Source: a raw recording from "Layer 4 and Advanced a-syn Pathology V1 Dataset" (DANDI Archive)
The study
Alpha-synuclein preformed fibrils, which seed Lewy-like aggregates, were injected into mouse primary visual cortex (V1), and neuronal calcium was imaged there in vivo, in layer 4 at 3-6 months and in another mouse line at an advanced stage.

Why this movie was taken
It is one of many runs collected to follow V1 activity after injection. Live Scnn1a-Cre:GCaMP8s mouse 1151, 5 months after injection; the file does not say whether it received fibrils or was a control. The run is labelled DG, read as drifting gratings; stimulus times are not stored. Two-photon imaging of GCaMP8s, targeted mainly to layer 4 excitatory neurons; it brightens when they fire and does not label aggregates. Left: fluorescence, fixed contrast. Right: same field, dF/F above each pixel's 30th percentile in this clip, 0% (black) to +111% (white); fine speckle is noise, embossed edges are tissue motion. Imaged at 10 Hz, 4 raw frames averaged per movie frame (0.4 s); 150 frames, 0 to 59.6 s, excerpted from a 1500-frame run. Frames rigidly aligned and smoothed; bleaching not corrected. Spatial scale not recorded; the picture may be rotated or mirrored. Not chosen for its content, so it may be uneventful.

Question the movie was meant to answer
Which labelled cells in this V1 field change in calcium signal during the visual stimulation run, when, and are any changes shared between cells?

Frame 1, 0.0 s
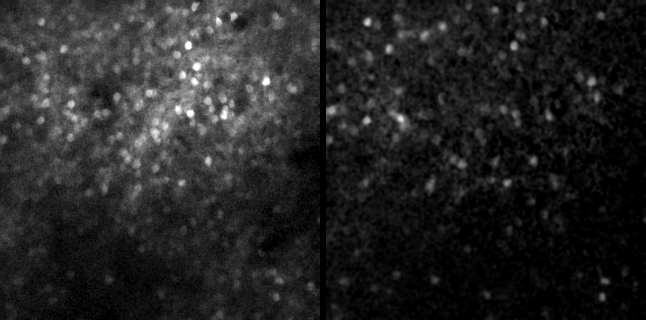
This field holds excitatory neurons of mouse primary visual cortex, mainly the small, densely packed layer 4 cells that Scnn1a-Cre targets. In healthy cortex, layer 4 receives visual input from the thalamus, amplifies it through local recurrent connections and passes it on, largely to layer 2/3; inhibitory neurons, unlabelled here, keep firing sparse. Each action potential opens voltage-gated calcium channels, and GCaMP8s brightens as it binds the incoming calcium, then dims over hundreds of milliseconds as pumps clear it. The run tests which cells gratings recruit, and whether they act together, five months after an injection that may or may not have seeded alpha-synuclein aggregates.

At this moment the population is sparsely active. Labelled somata crowd one broad band and thin out elsewhere, probably through uneven expression or depth, while dark gaps are probably blood vessels. Only scattered somata stand above their own baselines, and many cells bright in raw fluorescence do not, so resting brightness is a poor guide to firing. The strongest signal, left of centre in the dF/F map, is elongated, suggesting a soma with a process or touching neighbours. Cells elevated together in one frame could share input or coincide by chance, and without stimulus times none can be called visually driven.

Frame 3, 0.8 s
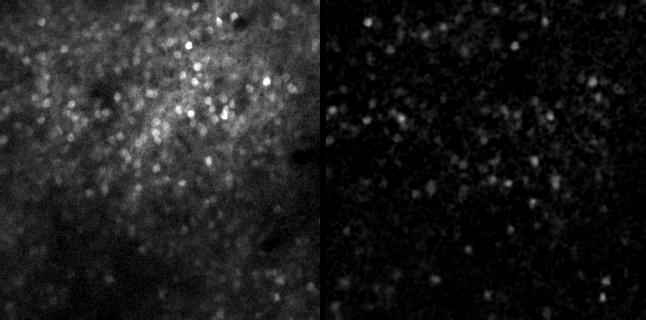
The population is mostly quieting: calcium drains from several somata faster than new spikes replace it. The elongated signal left of centre fades step by step over 0.8 s, with its core outlasting its extension, and the soma just to its left and the adjacent pair near the middle dim too. A steady fall across successive frames fits calcium being pumped out and GCaMP8s releasing it after firing that probably began before the clip.

The faint haze between somata also drops, most clearly in the upper left. That haze probably mixes dendrites, axons and out-of-focus cells, so its fall hints at a shared decline in local activity, though a slight focus shift could dim it too.

The decline is not uniform. A soma near the upper left edge stays elevated, probably through continued firing, and a few small somata below and right of centre become clearer. Individual cells therefore still follow their own timing, and no synchronous recruitment appears.

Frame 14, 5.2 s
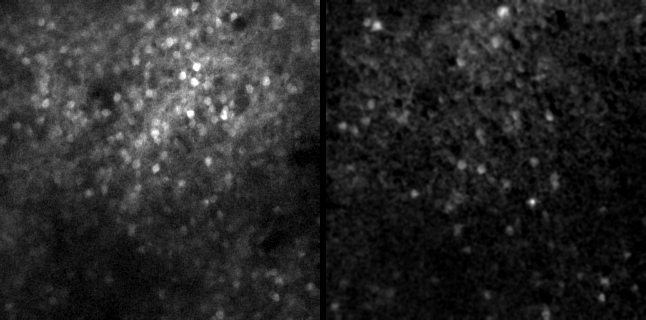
The population goes quiet and is then re-engaged by a different set of cells. By 1.6 s almost no soma stands clear of its baseline, and the elongated signal left of centre is nearly spent. At 2.4 s a soma on the left jumps up within a frame or two, probably a spike burst, then fades over nearly 3 s, slowly enough to suggest some continued firing. Others follow in turn: a pair near the centre peaks around 3.6 to 4.4 s, then a soma at the top edge and one below and right of centre brighten by 5.2 s. At the upper left edge, the cell that stayed elevated earlier gives way to its immediate neighbour. Staggered onsets argue against one synchronous volley.

The haze between somata does rise broadly, strongest in the upper field at 5.2 s. Shared activity in dendrites and axons could produce this, but embossed edges there show the tissue also moved, so a focus shift may contribute.

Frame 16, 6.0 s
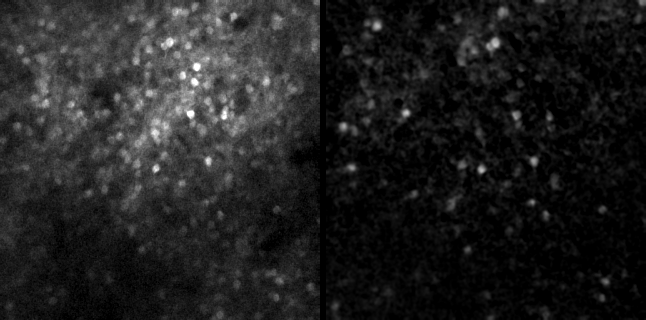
Activity in this population is shifting from a diffuse rise to a sparse set of firing cells. Over 0.8 s the haze between somata falls across the upper field while several somata brighten, so their rises are not simply spillover from surrounding dendrites and axons. Movement or refocusing could still explain part of the haze's fall.

The new signals build over one or two frames, as expected when fresh spikes admit calcium faster than it is cleared. A soma in the left-centre brightens by 5.6 s and further by 6.0 s, one right of centre rises by 5.6 s and holds, and two touching somata near the top stand out by 6.0 s. Meanwhile the soma below and right of centre fades quickly, suggesting a brief burst, and the top-edge cell dims.

Of two neighbours near the centre, the right one gains while the left weakens. Several onsets fall close together, perhaps through shared input, but neighbours still fire separately.

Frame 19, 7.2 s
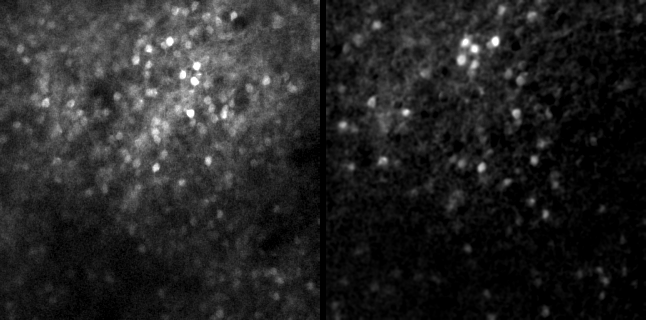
A local group of neighbouring neurons is now firing together, the clearest shared activity so far. In the upper field, the larger of the two touching somata and a cell just to its left brighten strongly by 6.4 s. A third joins by 6.8 s, and two more below sharpen through 7.2 s. Several hold their signal, so continued spiking is probably adding calcium about as fast as it is cleared. Their discrete outlines, some matched by brightening in raw fluorescence, argue against haze or motion alone.

Nearby V1 cells view overlapping parts of visual space, so common thalamic drive, perhaps amplified by recurrent excitation, could recruit them. The steps of about 0.4 s are far too long for single synaptic relays, and probably reflect different spike timing or build-up. Recruitment is selective: the smaller touching soma stays dim.

Elsewhere, the left-centre soma peaks around 6.4 to 6.8 s and then fades, while another below and left of it appears only at 7.2 s. Clustering alone indicates neither grating drive nor pathology.

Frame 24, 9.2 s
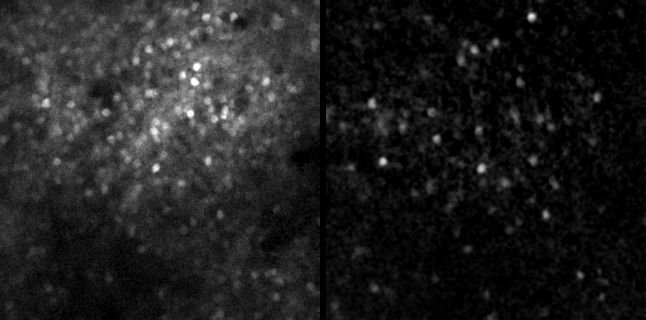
The local group is winding down together while firing moves to scattered cells elsewhere. In the upper cluster calcium falls over about 2 s, but not in lockstep: the upper-left member is dimmer by 7.6 s, whereas the large lower-left one holds until about 8.0 s. Shared drive has probably weakened, with each cell's residual spiking setting its decay.

As the group fades, a soma near the top edge climbs from 7.6 s and stays strong through 9.2 s, too long for a single spike's transient, so it is probably still firing. Two left-side somata rise by 7.6 s, hold for over a second, then dim. A patch between them brightens without a clear cell outline, probably dendrites or out-of-focus cells. Below centre, one soma weakens by 8.0 s and recovers by 9.2 s, suggesting renewed firing.

Two left-centre somata emerge by 8.8 s, though dark edges beside one at 8.4 s mean tissue motion may contribute. The haze is low by 9.2 s: the shared episode has given way to staggered, individual activity.

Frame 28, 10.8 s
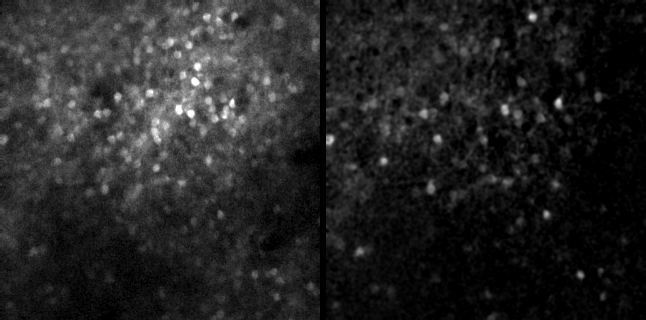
The population passes through another lull and is then re-engaged by a new set of cells. The upper group's remaining signal drains by 10.0 s, and the soma below centre fades through 10.4 s, as expected if spiking has slowed and calcium is being cleared. The top-edge soma stays bright throughout, so it probably keeps firing independently of these changes.

By 10.8 s several separated somata brighten almost together: one near the centre, which also brightens clearly in raw fluorescence, two in the left-centre, one below them, and one at the left edge whose dim core fits a nucleus that excludes GCaMP. A soma right of centre had started by 10.4 s. These near-coincident onsets suggest shared input, possibly thalamic, reaching selected cells.

The haze rises with them from 10.4 s, mainly in the upper left, consistent with renewed dendritic and axonal activity. However, embossed edges at 10.4 s and darkening along the right margin mean motion or refocusing may contribute.

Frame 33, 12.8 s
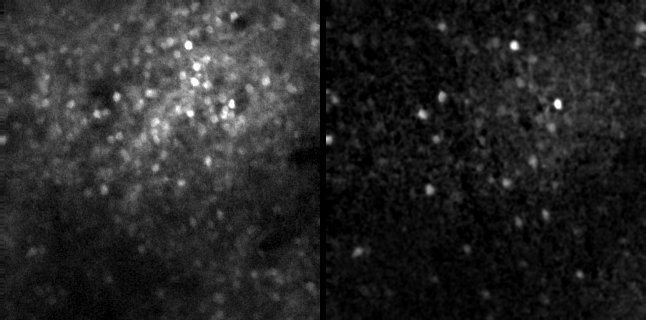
The near-coincident recruitment at 10.8 s breaks up into cells with very different firing durations. The centre soma fades from 11.6 s, consistent with brief firing followed by calcium clearance, whereas the one directly below the left-centre pair dims only slightly and is still visible at 12.8 s. The soma right of centre keeps gaining until about 12.0 s and stays strong, so its spikes probably keep adding calcium; the left-edge cell also persists. A near-shared onset therefore did not impose a shared duration, perhaps because the cells differ in input or inhibition.

New cells join separately: the two left-centre somata strengthen by 11.2 and 11.6 s and hold to 12.4 s, a top soma jumps up at 11.6 s and fades within about a second, and an upper one jumps at 12.0 s and is brightest at 12.8 s. The top-edge cell finally goes quiet.

By 12.8 s the haze has fallen on the left and risen on the right. This could reflect local dendritic and axonal activity shifting, but such a broad gradient could equally come from refocusing.

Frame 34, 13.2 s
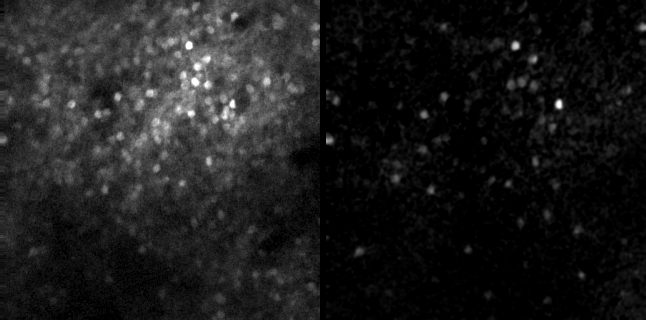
The diffuse signal collapses while a small upper group begins to brighten. Haze falls across most of the field in a single 0.4 s step, including the right side where it had just risen. Somata also shift slightly, so refocusing or motion now looks a likelier cause of that haze than a wave of dendritic and axonal activity, though a true fall in local activity could contribute.

Against this darker background, a soma just below the bright upper cell and three in a row beneath it gain signal. Two were already faintly elevated, so firing is probably building in neighbours that share input. However, they also sharpen in raw fluorescence, and a focus shift could make adjacent cells appear together; whether they hold their signal will help decide.

The soma right of centre stays strong, probably still spiking, and the left-edge cell persists. The upper cell and both left-centre somata dim, consistent with slowing spikes, though the same focus shift may exaggerate their loss.

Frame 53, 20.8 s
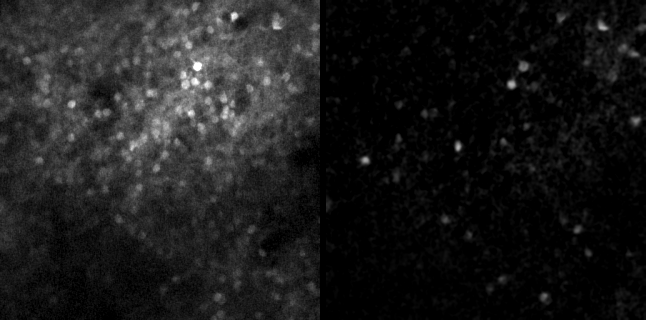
The population drifts into its deepest lull so far, and the set of cells in view then changes. Haze and most somata fall to baseline by 16 to 18.4 s. Reduced spiking may contribute, but the imaged depth has probably shifted as well: between about 13 and 20 s the fine texture of the tissue changes progressively, even where no somata lie. Somata that had been weakly raised since the start drop out across the field while others, dark until now, emerge. A cell leaving the focal plane would dim just like one that stops firing.

The soma right of centre fades over about 5 s, far slower than GCaMP8s alone would impose, so tapering spikes, slow defocus or both are at work; the left-edge cell also goes quiet.

The three-cell row does not hold together, weakening the idea of shared build-up at 13.2 s. Its left member alone strengthens by 16.8 s, stays detectable through the lull and is bright at 20.8 s, when its upper-right neighbour also rises. A central soma silent until 16.4 s appears at 16.8 s and strengthens by 19.6 s, and a left-side soma brightens gradually from about 18 s. Several cells near the upper-right edge join, but their wedge-like shapes suggest motion contributes. These slow rises are weak evidence for new firing.

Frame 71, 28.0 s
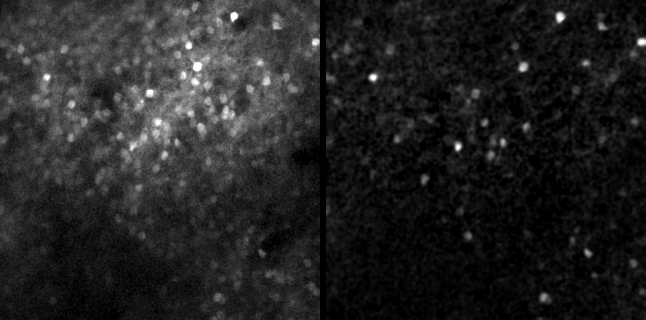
The population climbs out of a second brief lull into several seconds of overlapping, sustained firing. The pair active at 20.8 s separates: the left member of the row falls by more than half by 22.0 s, while its upper-right neighbour recovers by 24.0 s, peaks around 25.6 to 26.8 s and is dimmer by 28.0 s. At that peak, fine processes radiate from this neighbour's soma. They are probably dendrites carrying calcium, perhaps from back-propagating spikes during strong firing.

A top-edge soma, different from the one that fired at 8 to 12 s, builds from about 22 s and stays bright to 28.0 s, and the central soma remains active throughout, so both probably keep spiking. A cell to the right of the central soma peaks earlier, at 23.2 s. An upper-right-edge cell becomes strong by 26.4 s, and a left-side soma strengthens in steps to 28.0 s.

The tissue's fine texture, which had been changing, is nearly steady from about 22 s. These later rises, each at its own moment, are therefore more likely to be firing than cells drifting into focus. Overlapping activity with staggered onsets could reflect a shared rise in excitability or drive, with each cell's own input setting its timing. The haze rises only modestly and unevenly, so it adds little evidence for a common event.

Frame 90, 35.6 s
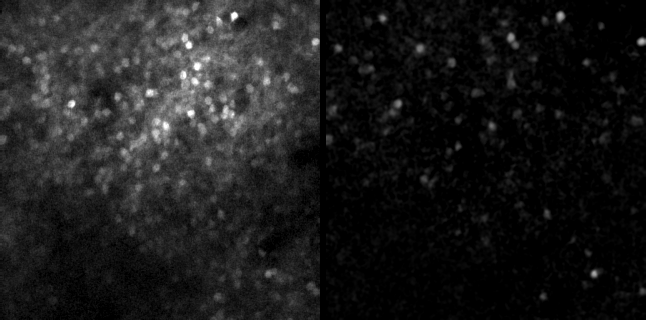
The sustained episode breaks up cell by cell, then a few separated cells brighten within about a second. The left-side soma active at 28.0 s has lost about two thirds of its signal by 30.4 s, when a neighbour below and right of it lights up. The central soma weakens from 30.4 to 33.2 s and the upper soma dims as the cell just above it rises. The top-edge soma stays strong to 34.0 s before weakening, and the upper-right-edge cell persists, so both probably kept spiking.

A soma near the centre steps up at 33.6 s and peaks at 34.0 s, while one in the lower right climbs from 33.6 to 34.4 s. Their raw fluorescence rises, favouring real spikes, and they stand out at 34.4 s beside other cells, including a left-edge soma already raised since 30.4 s. Shared input could recruit them, but few onsets truly coincide. Between about 33 and 35.6 s the fine tissue texture also swings partway back toward its appearance at the start of the clip, and several somata last seen then faintly return. Refocusing therefore probably explains part of this apparent recruitment and of the losses around it.

By 35.6 s the haze has collapsed and most of these cells have dimmed. The lower-right soma remains detectable, while a different, weaker set appears in the upper left.

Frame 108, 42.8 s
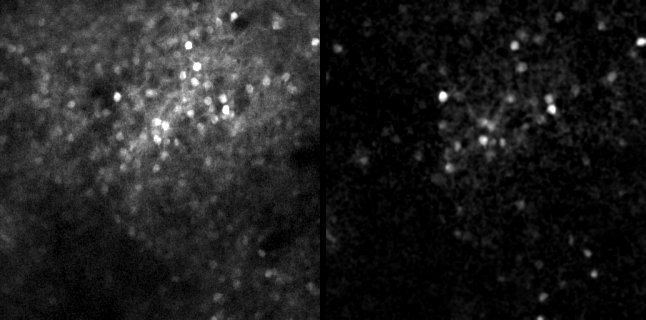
One separated group stays visible for about 5 s, then a largely different group replaces it within about a second. From 36.8 s the weak upper-left signals fade, and somata right of centre, in the left-centre and in the lower right rise. Several are cells seen earlier: the soma that was central to the activity from 20 to 33 s strengthens to 40.4 s, when its right-hand neighbour, which peaked at 23.2 s, rejoins it. As they return, the fine texture of the tissue comes back to its appearance at 20 to 28 s. The imaged depth has therefore probably returned as well, and some of these cells may have come back into focus rather than resumed firing. Most dim with the haze at 38.0 s and then recover.

Between 41.6 and 42.8 s that pair dims sharply, while a left-side soma, last active at 11 to 16 s, and another central cell brighten several-fold within a frame or two. In a touching pair right of centre, the upper cell peaks at 41.6 s, then weakens as its lower neighbour takes over. About eleven somata step up within 0.8 s, more than independent timing would readily give, so a change in shared input, perhaps a new grating orientation, is plausible. Stimulus times are missing, and the plane also starts to shift here, which could help some cells in and others out. The left-side cell's abrupt, large rise in raw fluorescence favours firing.

Haze and fine processes brighten around the newly active central cells, probably dendrites and axons engaged locally, though refocusing may contribute.

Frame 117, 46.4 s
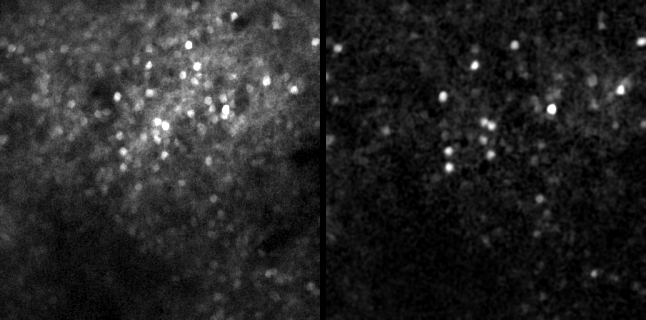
The group that took over by 42.8 s settles into sustained firing with a slowly changing membership. The left-side soma, the lower cell of the touching pair right of centre and the right-edge cell stay bright to 46.4 s, far longer than a single spike's transient, so spiking probably continues. The lower cell persists as its upper neighbour fades after 43.2 s, leaving only a diffuse patch, perhaps neuropil.

Within the central cluster, the brightest soma weakens by 44.0 s while the two just above it stand out and one below rises by 44.8 s. In the left-centre, a second soma joins its neighbour at 43.2 s, and both hold. All remain distinct when the haze nearly vanishes at 44.8 s, so spillover cannot explain them. The central processes fade, consistent with weaker dendritic or axonal activity.

New cells join separately: an upper soma, part of the local group that fired at 6.8 s, jumps up by 45.6 s, as a cell near the upper-left edge strengthens, and one toward the right edge follows by 46.4 s. The upper soma more than doubles in a single frame, which favours firing. Sustained shared input could maintain the group, but these late entries suggest individual timing. Fine tissue texture is still changing through this interval, so slow fades and gradual entries may also reflect cells crossing the focal plane.

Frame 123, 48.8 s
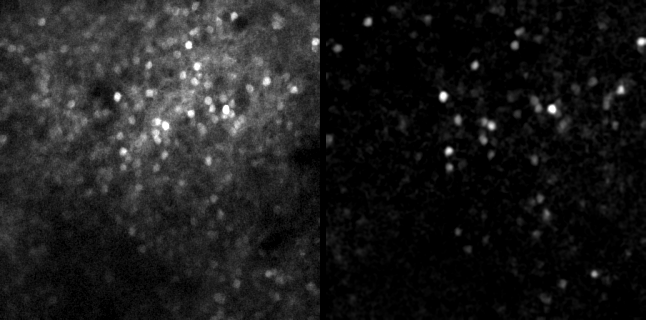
The sustained group is loosening cell by cell, with neighbouring cells following opposite courses. The left-side soma stays bright to 48.8 s, so its spiking probably continues. In the left-centre pair the lower cell drains while the upper one holds. In the central cluster the right cell of the upper two also persists as the lowest soma fades over about 2 s. Such divergence between cells so close together fits individual input or inhibition better than a common shutdown. However, the tissue's fine texture is still shifting toward its appearance at the start of the clip, and neighbours at slightly different depths would part in the same way as the plane moves.

The upper soma fades gradually from its level at 46.4 s, and the upper-left-edge cell does so from about 47 s, consistent with tapering firing. Others join weakly: a soma between the left-side cell and the left-centre pair rises from 47.2 s, peaks around 47.6 to 48.0 s, then dims, and one nearer the top-left edge builds by 48.0 s and holds.

The haze reaches its highest level of the clip around 47 to 48 s and then nearly vanishes at 48.8 s, but the persistent somata barely change, so their signal is not neuropil spillover. Reduced local activity or refocusing could explain that drop.

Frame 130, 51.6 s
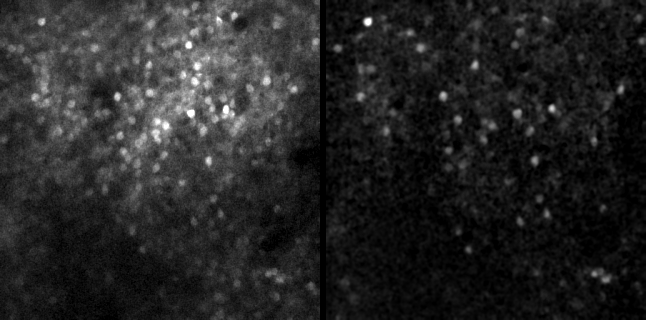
The sustained group fades almost together over about 2 s as other cells brighten. The left-side soma holds to about 50.0 s, then dims steadily. The lower cell of the touching pair right of centre and the right-edge cell also fade, and the left-centre cells weaken. Overlapping, gradual declines fit a waning shared input and tapering spikes. They also fit a moving focal plane: by 51.6 s the fine texture of the tissue again resembles the first seconds of the clip, and weakly active somata seen then reappear across the field. The two causes cannot be separated here.

The top-left soma, which was raised in the opening seconds and returned at about 48 s, jumps to full strength by 50.4 s and stays strong, so it probably keeps spiking. From 50.0 to 50.4 s a loose cluster near the left edge brightens, somata and surrounding haze together and also in raw fluorescence, before the wider haze rises at 51.2 s. That order favours local recruitment, including dendrites and axons, though refocusing could contribute to the later, broader rise.

To the right of the cells that fired at 40 s, a central soma and one below it strengthen by 51.6 s, while the lower-right cell is joined by touching neighbours from 50.8 s.

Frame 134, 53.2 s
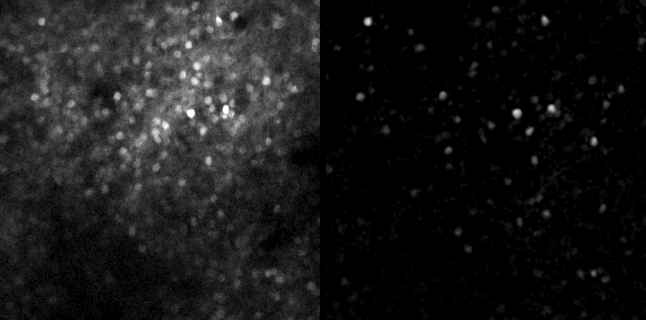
A small set of separated cells steps up in the same 0.4 s frame, and a few of them then carry the activity as the wider population falls quiet. At 52.0 s a soma just below and right of the central one, another toward the right edge and a top-edge soma all brighten sharply, as does another cell near the right edge that soon fades, fitting only a few spikes. Shared input could time these onsets together, but four cells in one frame could also coincide by chance, and the haze is high at that moment. The first three hold to 53.2 s, so their firing outlasts the onset.

The central soma does not join them. It holds a modest signal until 52.4 s, then surges by 52.8 s, also in raw fluorescence, and is already dimmer at 53.2 s. A short spike burst followed by calcium clearance fits this best. The surge comes as the haze falls, so neither spillover nor a field-wide refocus explains it. The soma right of centre barely changes throughout, suggesting steady firing.

The left-edge haze and the lower-right cells drain, and by 53.2 s the haze across the field has collapsed, through reduced shared activity, refocusing or both. Faint branching lines below and right of centre may be dendrites.

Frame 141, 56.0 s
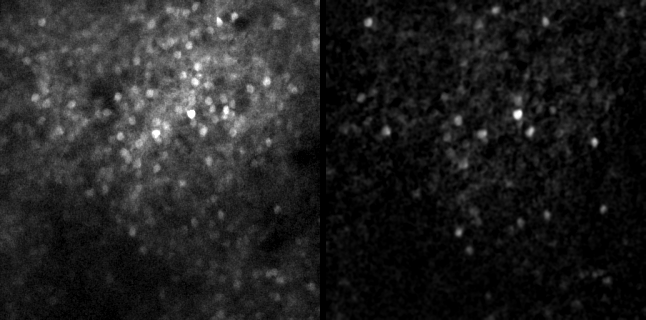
The central neuron fires again while its right-hand neighbour falls silent, so firing shifts between nearby cells. The central soma dims to 54.0 s but never reaches baseline, then climbs from 55.6 s to its strongest signal of this interval at 56.0 s, also in raw fluorescence. Residual spiking probably bridged two bursts. The cell just below and right of it follows a similar dip and recovery, perhaps through shared input. In contrast, the soma right of centre drains over about 3 s, so the steady firing inferred earlier has tapered.

A left-centre soma emerges at 54.0 s, strengthens by 55.2 s and holds; a smaller one above and left of it and a left-side soma follow by 56.0 s. Meanwhile a cell farther left in the upper field fades gradually, and the top-left soma weakens but persists.

The haze rises broadly from 54.4 s, perhaps with renewed dendritic and axonal activity, but embossing at 55.6 s means motion contributes. The central soma's rise far exceeds this background, favouring real firing.

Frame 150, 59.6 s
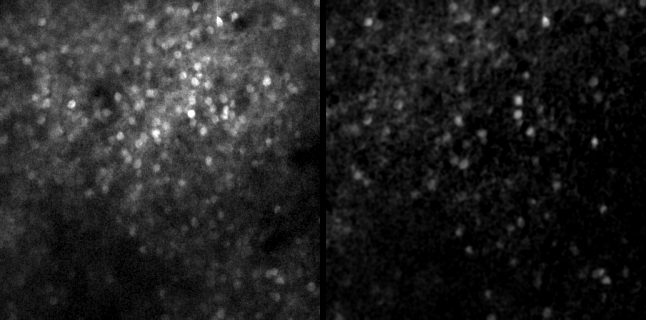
Firing passes to the central neuron's immediate upper neighbour, then both settle into a shared, weaker signal as the clip ends. The neighbour is faint at 56.0 s, jumps by 56.8 s, peaks around 57.2 to 57.6 s and partly fades by 58.4 s, as expected of a spike burst followed by clearance. The lower cell has already dropped by 56.8 s but then holds, so both probably keep spiking at a reduced rate. Shared input with offset timing could explain this, as could a direct connection, which calcium imaging cannot test.

A left-centre pair rises by 56.8 s and slowly weakens, while the left-side soma drains and the cell toward the right edge persists. The haze falls in the lower and right field by 57.6 s but lingers at upper left, through local activity or uneven focus. The top-edge soma brightens again at 59.6 s.

Across the minute, small groups share episodes, but no field-wide synchronous volley appears. The tissue's fine texture leaves its opening state at about 13 s and is back near it for these last seconds, so a slow excursion in imaged depth probably helped decide which cells were visible when. Without stimulus times or treatment identity, neither grating drive nor pathology can be inferred.

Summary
Labelled V1 neurons, mainly layer 4 excitatory cells, report spiking as calcium enters, GCaMP8s brightens, and clearance dims it. In healthy cortex, thalamic input, recurrent excitation and inhibition would set which cells fire. Over this minute, activity stayed sparse and its visible membership kept changing. After an early lull (about 1.6 s), an upper group fired together (6.4 to 8 s), then wound down as scattered cells took over (9.2 s). Separated somata rose close together from 10.8 s but lasted very differently. After the deepest lull (16 to 18.4 s), different cells appeared and overlapped in sustained activity (about 22 to 34 s). Many returned at 36.8 to 41.6 s, then gave way at 41.6 to 42.8 s to a group that persisted, loosening, until about 50 s. Finally, a central neuron fired repeated bursts (52.8 and 56.0 s), and its upper neighbour peaked at 57.2 to 57.6 s.

Part of this turnover is probably not firing. The tissue's fine texture, even away from somata, left its opening state at about 13 to 20 s, swung partly back at 33 to 35.6 s, and returned by about 52 s. Two sets of somata rose and fell in opposition with it, as expected if the imaged depth moved slowly.

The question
The movie answers this partly. It shows which cells change and when: for example, one top-edge soma at 9.2 s, another at 23 to 34 s, and the central pair at 59.6 s. Abrupt, large rises in single cells are the safest evidence of firing; slow fades and entries at 13 to 20 s and 42 to 52 s are ambiguous. Shared change is clearest in the close-packed upper cluster at 6.4 to 7.2 s and in the turnover at 42.4 to 42.8 s. There, eleven of 156 measured somata stepped up within 0.8 s, more than randomly shifted timing usually gave, though depth was moving too. Onsets at 10.8, 34.4 and 52.0 s are weaker evidence. No field-wide synchronous volley appears. The movie cannot show whether gratings drove these changes, because stimulus times are missing, or whether fibrils altered them, because treatment is unknown.

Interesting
1. Near-coincident onsets did not impose a common duration (10.8 to 12.8 s). Shared input may recruit cells whose inhibition or other inputs then differ. I am moderately sure of the divergence, unsure of its cause. Aligning traces across repeated trials while manipulating inhibition would test this.

2. Some somata stayed bright for many seconds, such as a top-edge cell (about 23 to 34 s). GCaMP8s decay alone cannot explain this, so continued spiking is likely. It could be normal tuned responses, behavioural state or abnormal excitability; I cannot choose. In layer 2/3 of somatosensory cortex, striatal fibril seeding raised spontaneous activity and whisking-related correlation (PMC8643497), but this layer, area and stage differ. Stimulus timing, running and pupil records, and matched controls, ideally with targeted electrical recordings, would help.

3. Some cells return together: several active at 20 to 30 s reappear at 37 to 42 s, and weakly active cells from the opening reappear after about 47 s. This could be a recurring ensemble, but the tissue texture returns at the same times, so I favour a shift in depth for much of it. A calcium-insensitive second label and multi-plane imaging would separate the two, and would also show whether the haze that vanished at 48.8 s while somata persisted was neuropil or focus.

